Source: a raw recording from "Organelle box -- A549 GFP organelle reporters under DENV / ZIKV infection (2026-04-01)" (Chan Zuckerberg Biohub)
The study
Live A549 human lung adenocarcinoma cells, each well carrying one GFP-tagged organelle marker (SEC61B, TOMM20, EEA1 or CLTA), were imaged in 3D on a spinning-disk confocal in uninfected, dengue-virus and Zika-virus wells. The collection allows organelles and cell morphology to be compared over time across these conditions.

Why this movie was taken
It is one of 17 dengue fields with the TOMM20 marker, from well B3, and was not chosen for what it shows. Left: GFP-TOMM20, marking the mitochondrial outer membrane, as a maximum projection that may not span the cells' whole depth. Right: label-free phase reconstructed from brightfield, one plane. Four frames, at 0, 6, 12 and 18 h after the first frame; filming began a few hours after virus was added, exact delay and dose not given. Scale 0.352 µm per pixel. GFP has fixed contrast and gamma 0.7, so the brightest parts can saturate. No channel reports which cells are infected. There is no correction for bleaching, drift or focus, and cells can move, divide or detach unseen between frames.

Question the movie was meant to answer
Do the distribution, shape or brightness of the mitochondrial marker, and the appearance and number of cells, change over 18 h in a dengue-exposed well, and if so, when and in which cells?

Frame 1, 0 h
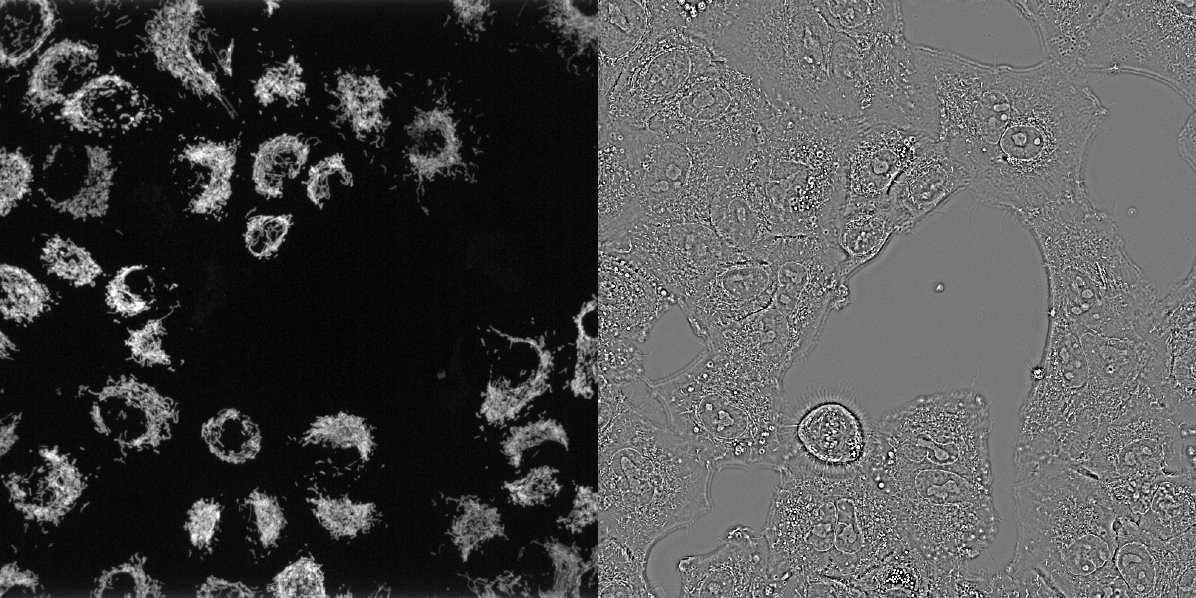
These A549 lung epithelial cells carry GFP on TOMM20, a receptor of the import complex in the mitochondrial outer membrane, so the marker outlines the organelle but does not report membrane potential or respiration. Mitochondria normally fuse, divide and travel along microtubules, and this balance sets whether they are threads or short pieces. Dengue virus replicates on remodelled ER membranes, which contact mitochondria. In other work it has been reported both to elongate mitochondria, by blocking DRP1-driven fission, and to fragment them, by cleaving mitofusins, so either direction is plausible here.

At this early stage the population looks largely healthy: cells are flat and spread in joined sheets around open gaps, with clear nuclei and nucleoli. Their mitochondria gather around the nucleus, often as a crescent on one side, leaving the periphery sparse. Shape already differs between cells: some hold short rods and dots, while small cells beside the central gap hold long threads. Some spread cells, including those lining the far side of that gap, show almost no GFP, probably from low expression. One rounded cell, tethered by retraction fibres, has its mitochondria ringed around a clear centre, probably in mitosis. Without an infection marker, none of this variation can be assigned to virus.

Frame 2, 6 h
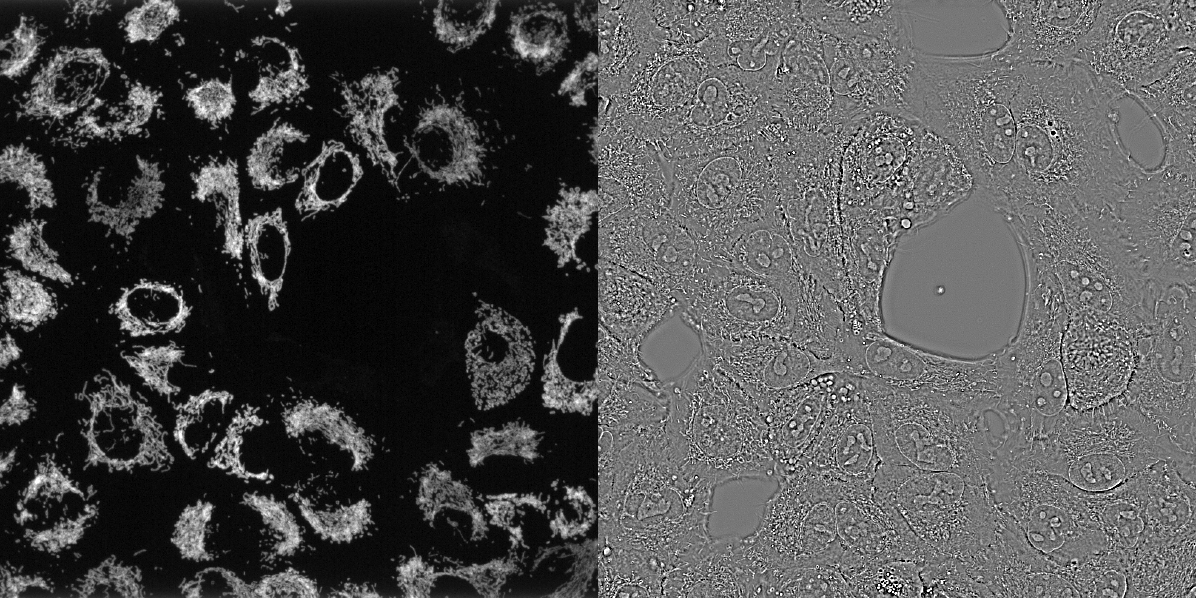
The epithelium is closing its gaps: cells have spread into the large central opening, which is now less than half its former area, and the gap near the right border is down to a narrow oval. Proliferation probably contributes. The tethered rounded cell is gone, and two small spread cells with separate mitochondrial clusters lie beside its site, probably its daughters, which supports the mitosis reading.

The mitochondria reorganise cell by cell. The small cells by the gap keep their threads but now wrap them around elongated nuclei, and a cell further left has apparently turned a crescent into a closed ring. Stretching, nuclear position and microtubule layout could explain this as well as virus-induced elongation. Toward the right, one granular, sharply bordered cell has short mitochondria dispersed throughout; it could be stressed, infected or preparing to divide, and its earlier identity is uncertain.

Most cells remain flat and similarly bright, so there is no population-wide fragmentation or visible cytopathic effect.

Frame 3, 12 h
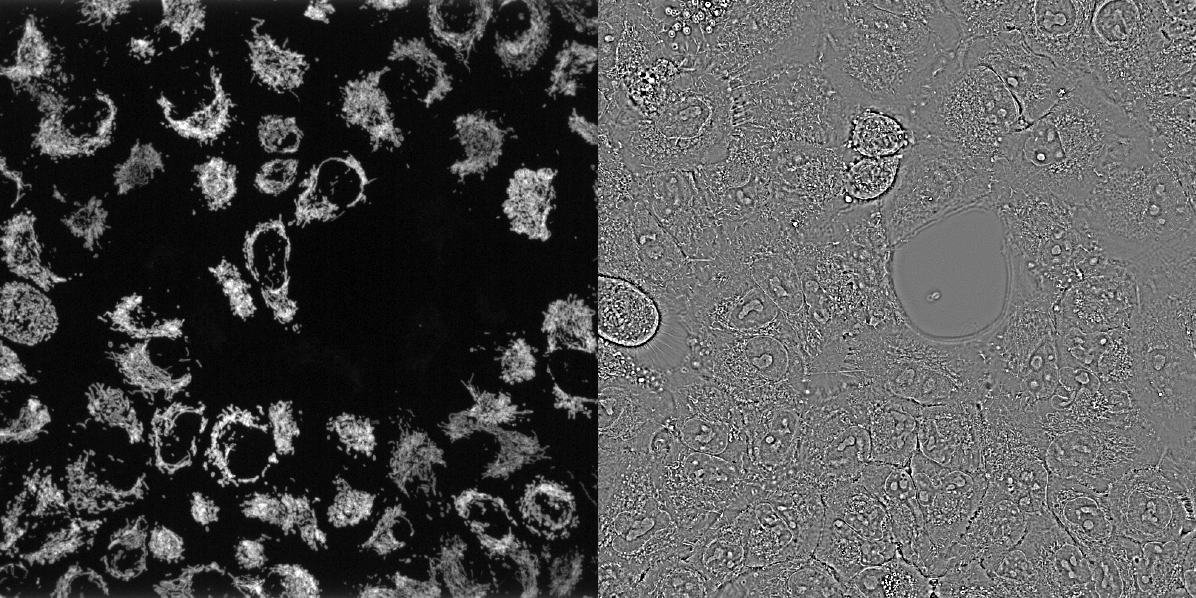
The monolayer is growing and sealing: cells have taken over the small gaps, and the central opening shrinks further, from about 1,900 to 1,300 µm², though less than before. Division visibly contributes. Two compact, rounded neighbours above this opening, each with its own mitochondria, are probably new daughters. A faint GFP cell at left is replaced by two equally faint clusters, consistent with daughters sharing their parent's low expression.

At the left edge, a rounded cell has short mitochondria dispersed throughout, probably at mitotic entry. Its retraction fibres fan across the former gap there, so it had apparently spread over that gap before rounding. In other cells, CDK1 activates DRP1 then, fragmenting mitochondria for partitioning (PMC7998912). The similar granular cell from 6 h is gone, with smaller clusters near its site, which favours division over stress.

The left-hand closed ring has apparently reopened into a crescent, so this arrangement looks reversible; gap-side threads persist. At the upper left, a coarse, vesicle-filled body has appeared over dim, scattered mitochondria where flat cells lay at 6 h, so one cell may be dying there. The round beads nearby say less, since a few were present at 0 h; a vesicle-packed cell at the lower edge has also been there since then. No virus-specific mitochondrial change stands out.

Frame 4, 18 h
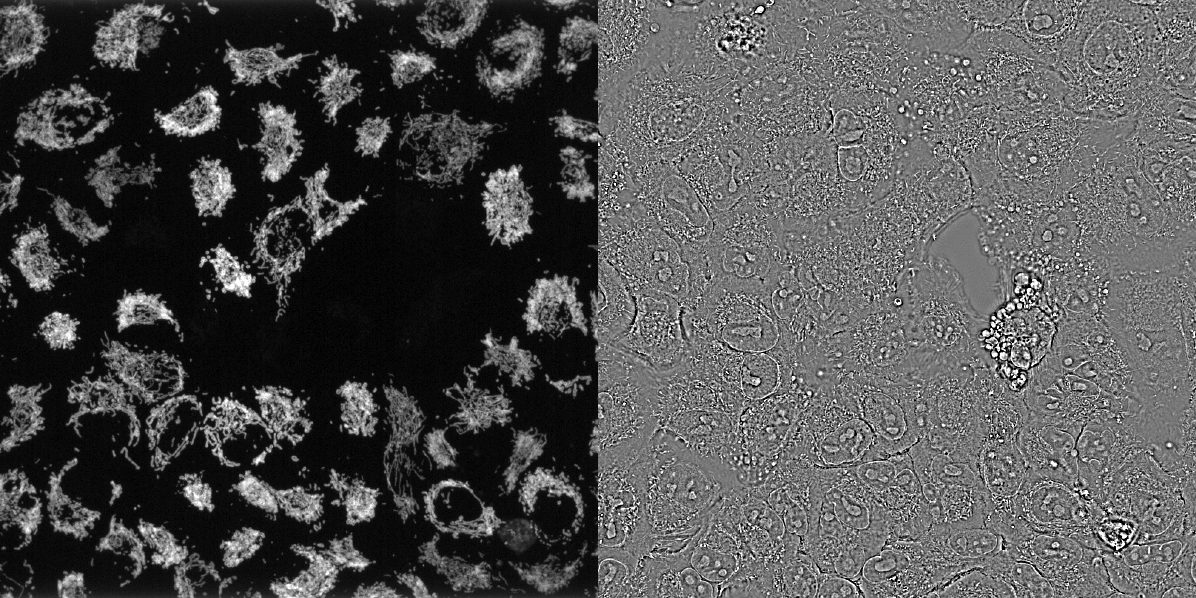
The monolayer keeps sealing, and the central opening is now a narrow remnant of roughly 300 µm², while individual cell deaths become clearer. Beside it, where cells were flat at 12 h, lies a blebbed, vesicle-filled cluster, probably a dying cell or its fragments. Its GFP is no stronger than in the low-expressing cells there, which fits an origin among them. At lower right, a small shrunken body carries dim, diffuse GFP with few discrete mitochondria, which suggests that the organelles have broken down, although a body lifted off the sheet would also blur. At upper left, a coarse vesicle-filled body again overlies dim GFP, nearly 40 µm from where one lay at 12 h; it could be the same remains, displaced, or a second death. Dengue could trigger such apoptosis, but so could crowding, failed mitosis or imaging stress.

The rounded left-edge cell is gone and compact cells occupy its site, consistent with division. The daughters above the gap have flattened into the sheet.

Mitochondria loosen in single cells: probably the same upper-right cell that was compact at 12 h now spreads its threads, and a cell toward the lower right draws its threads into long parallel bundles. The loose networks at lower left are not new, as similar ones were there at 6 and 12 h, and many neighbours stay densely packed. Reduced fission, perhaps viral, or cell spreading could explain the loosening. Without infection status, neither loosening nor death can be assigned to dengue.

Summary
TOMM20 sits in the mitochondrial outer membrane, so GFP shows how these A549 cells arrange their mitochondria. Fusion, fission, microtubule transport and the space around the nucleus together set that arrangement. At 0 h, mostly flat cells surrounded open gaps and held perinuclear crescents or rings, with short pieces in some and threads in others. By 6 h, spreading and probably division had more than halved the central gap. The rounded cell was replaced by two likely daughters, and the gap-side cells wrapped threads around elongated nuclei. At 12 h the small gaps were taken over, compact pairs suggested recent divisions, and a rounded cell with dispersed, short mitochondria was probably entering mitosis. By 18 h the sheet was almost closed. A few cells had loosened their threads, while a blebbed cluster, a shrunken body with diffuse GFP and a coarse body over dim GFP indicated local death. The main story is a growing, sealing epithelium whose mitochondria reorganise cell by cell.

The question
Partly. Mitochondrial distribution and shape change in individual cells: threads wrap nuclei at 6 h, short mitochondria disperse in rounded or sharply bordered cells at 6 and 12 h, and single cells at upper right and toward the lower right hold looser or longer threads at 18 h. Loose networks at lower left were already present at 6 h, so there is no visible population-wide elongation or fragmentation. Average brightness within mitochondria stays within about 5% throughout, although saturation, bleaching and the limited depth could hide a change. Cells become more numerous and crowded: open space falls from about a fifth of the field to under 1%, though unseen movement prevents an exact division count. Vesicle-packed cells and beads exist from 0 h, a possibly dying cell appears at 12 h and clearer deaths at 18 h. The movie cannot say whether dengue causes any of this, because infection is unmarked. Two uninfected fields of the same dataset also close their gaps (from about 26–29% open to 4–6%) and divide, and the one with GFP shows rings, crescents and threads at steady brightness in its focused frames. Sealing and varied mitochondrial shape therefore need no virus. Blebbed remains also appear by 18 h in another field of this well and look scarcer in the uninfected fields, but so few fields cannot settle it.

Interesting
1. The cells lining the far side of the central gap show almost no GFP at 0 h, and a dark patch persists to 18 h. A trace of signal above the empty gap could be weak expression or autofluorescence. They could be a clone that silenced or lost the tag. Low expression is likely, clonality a guess. A mitochondrial dye, TOMM20 antibody staining and lineage tracking would test it.

2. Likely gap-side cells keep thread-like mitochondria while neighbours stay compact, and a few cells elsewhere loosen at 18 h. This could reflect a lasting cell state, spreading or reduced fission. The difference is clear, its cause and individual identities uncertain. Frequent imaging, phospho-DRP1 and dengue NS3 staining, and matched uninfected wells would separate these.

3. One cell apparently changes from crescent to ring and back between 0 and 12 h. Nuclear movement or microtubule repositioning could do this without fusion or fission. Confidence is moderate, as six-hour gaps make identity uncertain. Minute-scale 3D imaging with nuclear and microtubule markers, with and without nocodazole, would test it.

